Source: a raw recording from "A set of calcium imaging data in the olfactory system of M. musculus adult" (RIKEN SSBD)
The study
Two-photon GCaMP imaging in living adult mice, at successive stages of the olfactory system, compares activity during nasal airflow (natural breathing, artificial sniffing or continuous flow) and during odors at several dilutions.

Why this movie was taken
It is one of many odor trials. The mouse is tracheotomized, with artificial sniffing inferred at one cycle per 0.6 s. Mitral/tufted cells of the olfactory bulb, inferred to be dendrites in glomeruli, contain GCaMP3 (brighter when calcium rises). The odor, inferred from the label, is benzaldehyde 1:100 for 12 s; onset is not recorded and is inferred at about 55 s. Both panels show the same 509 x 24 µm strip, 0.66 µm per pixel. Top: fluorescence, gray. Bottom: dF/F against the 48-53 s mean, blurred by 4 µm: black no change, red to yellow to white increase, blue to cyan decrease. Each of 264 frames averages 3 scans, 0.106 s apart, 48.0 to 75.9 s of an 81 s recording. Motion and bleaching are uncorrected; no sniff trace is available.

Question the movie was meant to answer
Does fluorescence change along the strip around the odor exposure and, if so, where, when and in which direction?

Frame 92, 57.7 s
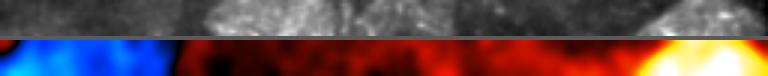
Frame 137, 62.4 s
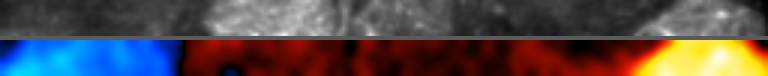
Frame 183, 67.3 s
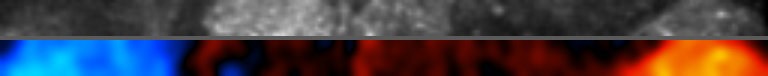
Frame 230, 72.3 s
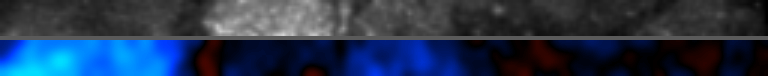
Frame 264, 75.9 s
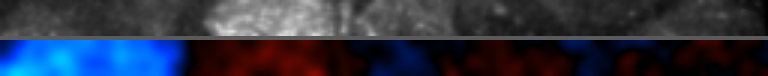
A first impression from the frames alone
One excitatory sniff, then silence that outlasts the odor. These tufts are excited by the first odor sniff (about 50% above their mean at 55.2-55.4 s). They are at or below their mean by 56.0 s and lose nearly all airflow ripple. They are still about 30-37% below their mean at 75.9 s, about 9 s after expected withdrawal, with only a faint ripple from about 74 s. Glomeruli tens of micrometres away keep cycling, so ventilation continues. Excitation first argues against simple receptor block. Inference: either strong inhibition is recruited within one sniff, or the sensory neurons are driven until firing fails and then stay adapted. Suppression lasting this long after neighbouring excitation has ended is hard to explain by inhibition from the visible excited glomerulus alone.

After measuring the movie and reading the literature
One burst, then silence that outlasts the odor
In one patch of mouse olfactory bulb, output-cell dendrites gave one burst at the first whiff of benzaldehyde, then went quiet, lost their breath-linked rhythm, and had barely begun to recover about nine seconds after the odor's expected end, in all four recordings of that patch; the cause was not tested.

What could not be tested comes first. No blank-air, other-odor, dilution, sensory-axon or drug recording exists for this field, and all four movies repeat one odor in one patch. The pattern is therefore well replicated within that patch; its cause is not shown.

Before odor, two dendritic tufts at the left end brighten and dim with each artificial sniff. At the first sniff with benzaldehyde they give one burst, then darken, with their mean below baseline by the second cycle in 8 of 8 tuft-trials. They pass below their lowest normal level within one to three cycles. They stay dark to the end: 37-49% below their mean in the last second across movies, with about 15-17% of the loss regained.

Raw light overstates the burst and understates the silence, because odor brightens the whole surface. Fine texture, which ignores that haze, still shows the burst above the average airflow peak in 4 of 4 movies (z 4.1-10.4), though modestly. It then falls to 22-33% of normal; an unrelated template gives near zero. Sideways motion is at most 1.3 µm. Averaging, blurring and excerpting cannot darken only one end, but they hide fine timing and the eventual recovery.

The airflow rhythm goes too. It is 1-3% of its normal size at 68.5-70 s and 12-18% at 75 s in 8 of 8, while a neighbour cycles throughout, so air still moves. The silence outlasts the right glomerulus's excitation by at least 5.7 s in 4 of 4.

I lean, at about 55%, to loss of sensory drive: the sensory neurons fire once, then stop sending spikes. The nearest paper opened, PMC11633753, shows this signature for strong ethyl tiglate in sensory terminals. Two findings count against me. That study saw a delayed rebound, absent here. And my own test failed to show that faster-adapting regions lose more afterwards (Spearman 0.26-0.66): M3 declines strongly and recovers, while mid1 hardly declines yet dips 17-20%. Post-odor loss follows airflow sensitivity better (0.77-0.94), but six regions in one field, two of them adjoining, settle nothing. Inhibition within the bulb, as argued in PMC11908152, stays at about 38%.

What remains as possibly new is narrow: lasting loss of the airflow rhythm itself in these tufts, without rebound within nine seconds. I did not find that in print after a limited search, and the unreadable source paper may plot these very traces. I score it a replicated new case of a known kind.

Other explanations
1. Inhibition inside the bulb, including from glomeruli outside the strip, about 38%. For: mid1 dips 17-20% after odor without much adaptation; PMC11908152 attributes falls in sensitive mitral/tufted glomeruli at high concentration to inhibition. Against: mid1 keeps an enlarged ripple during odor, and the silence outlasts visible excitation by at least 5.7 s (4 of 4). Neither excludes slow or off-strip inhibition.
2. Receptor block or inverse agonism without real excitation, about 4%. For: the raw burst is partly diffuse light. Against: the texture-only burst exceeds the mean airflow peak in 4 of 4 (z 4.1-10.4).
3. Focus shift, bleaching or display artefact, about 2%. Against: texture persists, other regions are stable, repeats in 4 of 4. A vertical shift cannot be measured directly.
4. Ventilation change, about 1%. Against: mid1 cycles throughout in 4 of 4. A blank-air trial is missing.

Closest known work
PMC11633753 (opened), nearest. Same: mitral/tufted glomerular calcium; strong odor gives a brief response then a fall below baseline; also in sensory terminals; modelled as depolarization block. Differs: ethyl tiglate and hexyl acetate; a delayed rebound after odor. Left as new: lasting loss of the airflow-locked ripple with no rebound within 9 s; I saw no such report in the passages read, not the whole paper.
PMC11908152 (opened): mitral/tufted responses that rise then fall with concentration, benzaldehyde included; explained by inhibition. Differs: concentration curves, not one-sniff silencing.
PMC4585128 (opened): 30 s odor weakens later odor responses for minutes, nerve stimulation spared, so peripheral. Differs: tests odor responses, not resting airflow signal.
PMC8474650 (opened): bulb output adapts to repeated odor while input stays stable; supports the inhibition or bulb rival.
PMC7335155 (opened): mixture antagonism in sensory neurons; a different phenomenon.

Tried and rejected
- 'Graded with adaptation': tested and rejected; Spearman 0.26-0.66, with M3 and mid1 as counterexamples.
- 'Collapse within a single cycle': rejected; one to three cycles by the below-trough measure. The frame-75 value in a check was where that search began, not a measured crossing.
- Raw brightness alone for the burst: inflated by diffuse light; texture used instead. Gap or dark subtraction gave -72 to -95% during odor but may over-correct, since the gap is odor-excited.
- Residual ripple during odor as real activity: phase differs from the tufts' own and is near noise.
- Progressive failure across trials: L1 baseline falls from 315-322 to 276, and texture z and raw burst are smallest in recording 10, but ripple fraction is stable; no claim.
- First registration attempt failed on a software argument; last search refused, allowance used, so literature on odor suppressing airflow rhythm was not fully searched.

